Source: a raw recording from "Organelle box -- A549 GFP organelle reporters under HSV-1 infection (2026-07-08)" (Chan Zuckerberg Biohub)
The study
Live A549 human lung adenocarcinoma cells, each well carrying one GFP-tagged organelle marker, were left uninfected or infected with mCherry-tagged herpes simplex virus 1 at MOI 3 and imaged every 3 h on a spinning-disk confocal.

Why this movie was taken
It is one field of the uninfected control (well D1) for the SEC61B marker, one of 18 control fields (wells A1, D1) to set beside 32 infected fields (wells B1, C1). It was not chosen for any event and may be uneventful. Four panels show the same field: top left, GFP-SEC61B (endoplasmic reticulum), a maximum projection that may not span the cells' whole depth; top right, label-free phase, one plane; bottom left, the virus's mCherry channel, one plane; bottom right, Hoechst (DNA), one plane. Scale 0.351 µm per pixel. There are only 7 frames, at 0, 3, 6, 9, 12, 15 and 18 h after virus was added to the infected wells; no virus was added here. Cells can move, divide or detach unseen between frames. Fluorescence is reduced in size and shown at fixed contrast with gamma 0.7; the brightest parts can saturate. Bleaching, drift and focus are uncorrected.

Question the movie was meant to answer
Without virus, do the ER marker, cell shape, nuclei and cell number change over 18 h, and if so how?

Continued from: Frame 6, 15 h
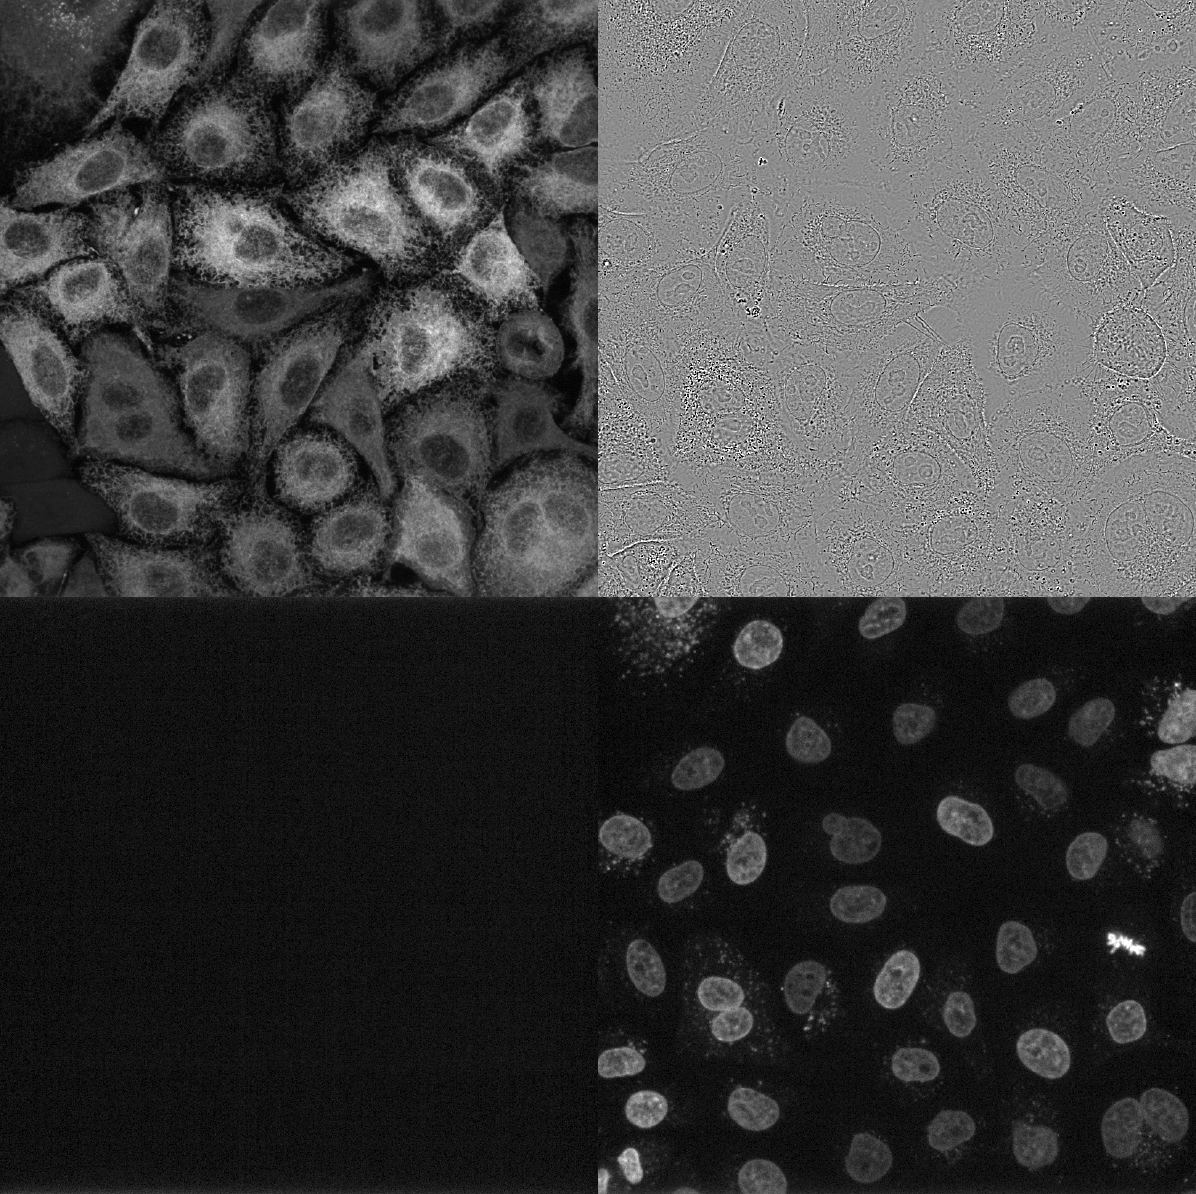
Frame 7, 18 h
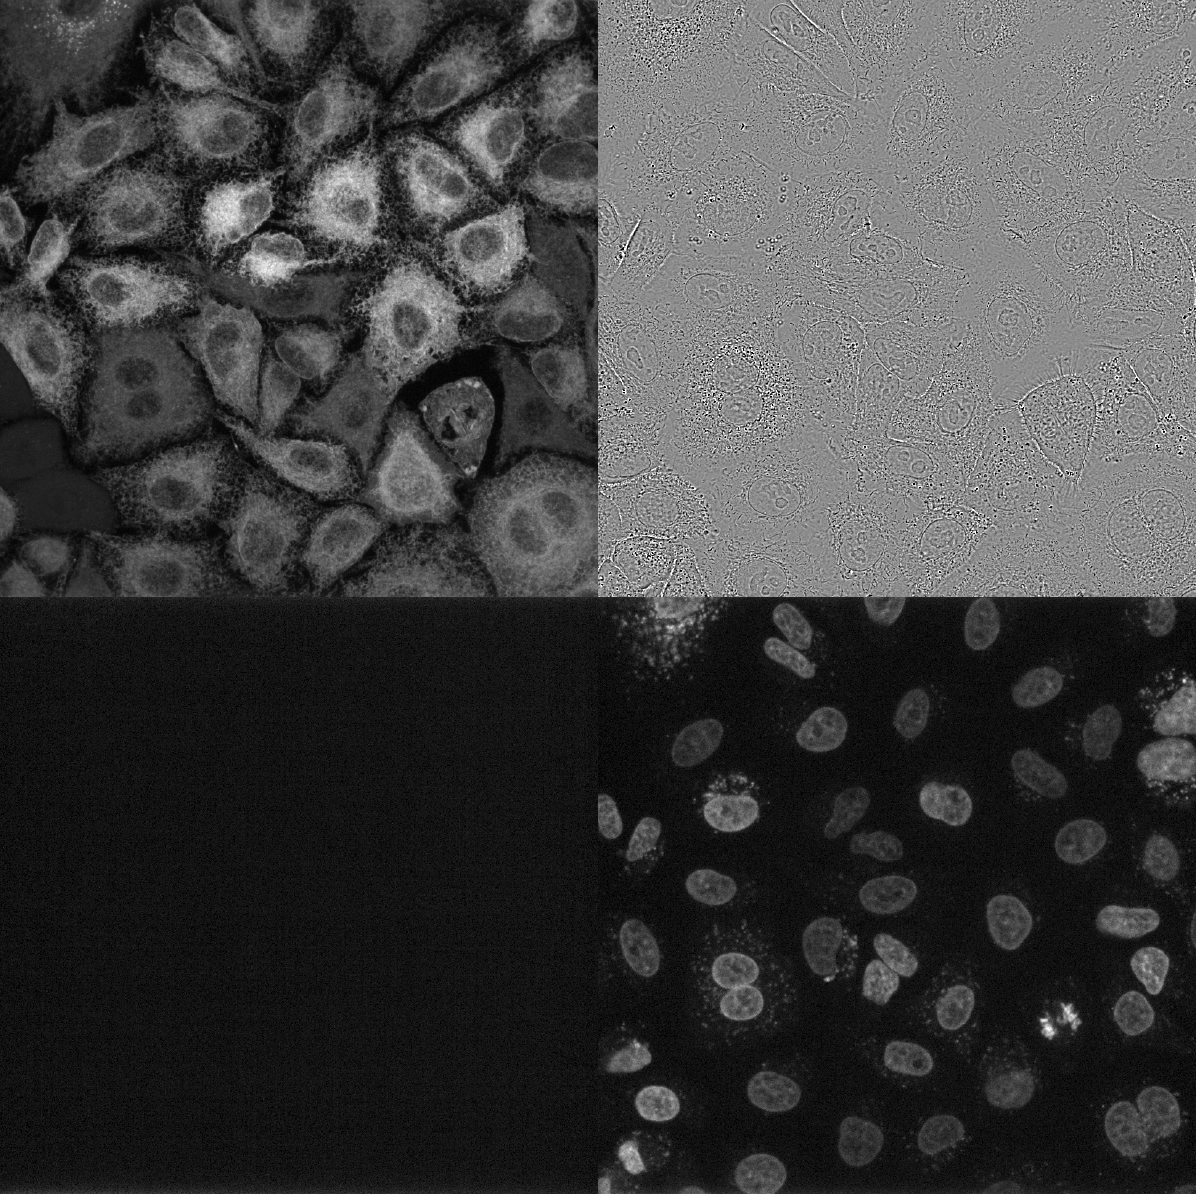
The layer ends the movie still dividing. The 15 h metaphase cell has given way to two neighbouring cells with interphase nuclei and renewed SEC61B rims, so it very probably completed mitosis within 3 h. Small pairs also replace four other cells, including the bright one with the lobed nucleus and the one that had slipped upward, probably through unseen divisions. The lobed-nucleus pair already has dense ER packed beside each nucleus.

A neighbour with a large, Hoechst-bright nucleus has entered mitosis. Its chromosomes form two similar, roughly parallel masses about 9 µm apart, each in a dark space in the SEC61B. That suits early anaphase, but the masses are ragged and SEC61B strands lie between them, so a disordered prometaphase remains possible. The cell has pulled away from neighbours but remains angular, with SEC61B gathered at its corners, perhaps where adhesions persist. The binucleate cell has spread again, keeping both nuclei.

Without virus, nuclei rose from roughly thirty to nearly fifty over 18 h, allowing for edge crossings. Interphase ER stayed perinuclear and reticular; its main reorganisation accompanied mitosis. mCherry stayed empty.

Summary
These uninfected A549 cells grow, crawl and divide, and their SEC61B-marked ER adjusts to each change of shape. At 0 h the cells were subconfluent, with SEC61B dense around the nucleus, at the nuclear envelope and in a lacy periphery. By 6 h, cells had crawled into gaps and paired smaller cells had replaced larger ones, probably through division. At 9 h one cell rounded up with clumped chromatin, its SEC61B diffuse with a few bright patches; by 12 h two interphase cells with reticular ER lay in its place. At 12 h a flat cell in the lower-left corner held condensed chromatin, probably mitotic, and two bright nuclei replaced it at 15 h. At 15 h another cell reached metaphase, its ER excluded from the chromosome plate, and by 18 h two cells with renewed SEC61B rims had replaced it. A further mitosis was under way at 18 h. Cell-free area fell from about 30% to 5% of the field. As known from other cells, nuclear-envelope membrane joins the mitotic ER and returns around daughter chromatin [PMC3501164], and ER is packed outside a membrane-free spindle zone [PMC9066052]. This would explain the rims' loss and return; the 3 h interval hides the intermediate steps.

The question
The movie answers it clearly for cell number and interphase ER organisation, but only partly overall. Nuclei rose from roughly thirty to nearly fifty (0 versus 18 h), allowing for edge crossings. Interphase ER stayed perinuclear and reticular throughout. Cells flattened and elongated as they moved and filled gaps (0, 6, 15 h), then packed together. Most nuclei stayed oval or lobed and median nuclear area stayed near 190–205 µm²; the clearest changes were mitotic condensation (9, 12, 15, 18 h) and small, paired nuclei. Most lineages are inferred across 3 h gaps. One lower-left nucleus stayed compact (about 86 µm²) and bright at 15–18 h, whereas an earlier daughter's nucleus enlarged within 3 h, so death there is not excluded. Nuclear Hoechst signal fell by about 40%, which bleaching, dye dilution and focus could explain; SEC61B amount cannot be judged without correcting bleaching and focus.

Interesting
1. Two binucleate cells, the former crescent cell and a very large one at the lower right, kept paired nuclei while neighbours divided. They may be polyploid cells in a long or arrested cycle. Persistence is fairly certain for the crescent cell and likely for the other. Arrest is a guess: some mononucleate neighbours did not divide either, and binucleate cells do not always arrest [PMC554097]. FUCCI reporters, p21 staining and longer imaging would test it.

2. The bright migrating cell kept a small nuclear lobe until 15 h, and an irregular-nucleus pair replaced it at 18 h. This could reflect lamina weakness or a past chromosome bridge passed through division. Persistence of the lobe is clear, inheritance tentative. Frequent imaging with labelled lamin and histone, plus karyotyping, would help.

3. The 18 h mitotic cell was angular with SEC61B gathered at its corners, unlike the rounded cells at 9 and 15 h. Its two similar chromosome masses, about 9 µm apart, suit early anaphase, though ragged edges leave a disordered prometaphase possible. It is not unique: another control field of this well holds a similar angular mitotic cell at 18 h, and the 12 h lower-left cell was flat yet probably divided. Incomplete rounding may reflect crowding, retained adhesions or impaired mitosis. The shape is clear; the cause and outcome are unknown. Imaging every few minutes with adhesion and spindle markers, comparing densities and light doses, would separate these.

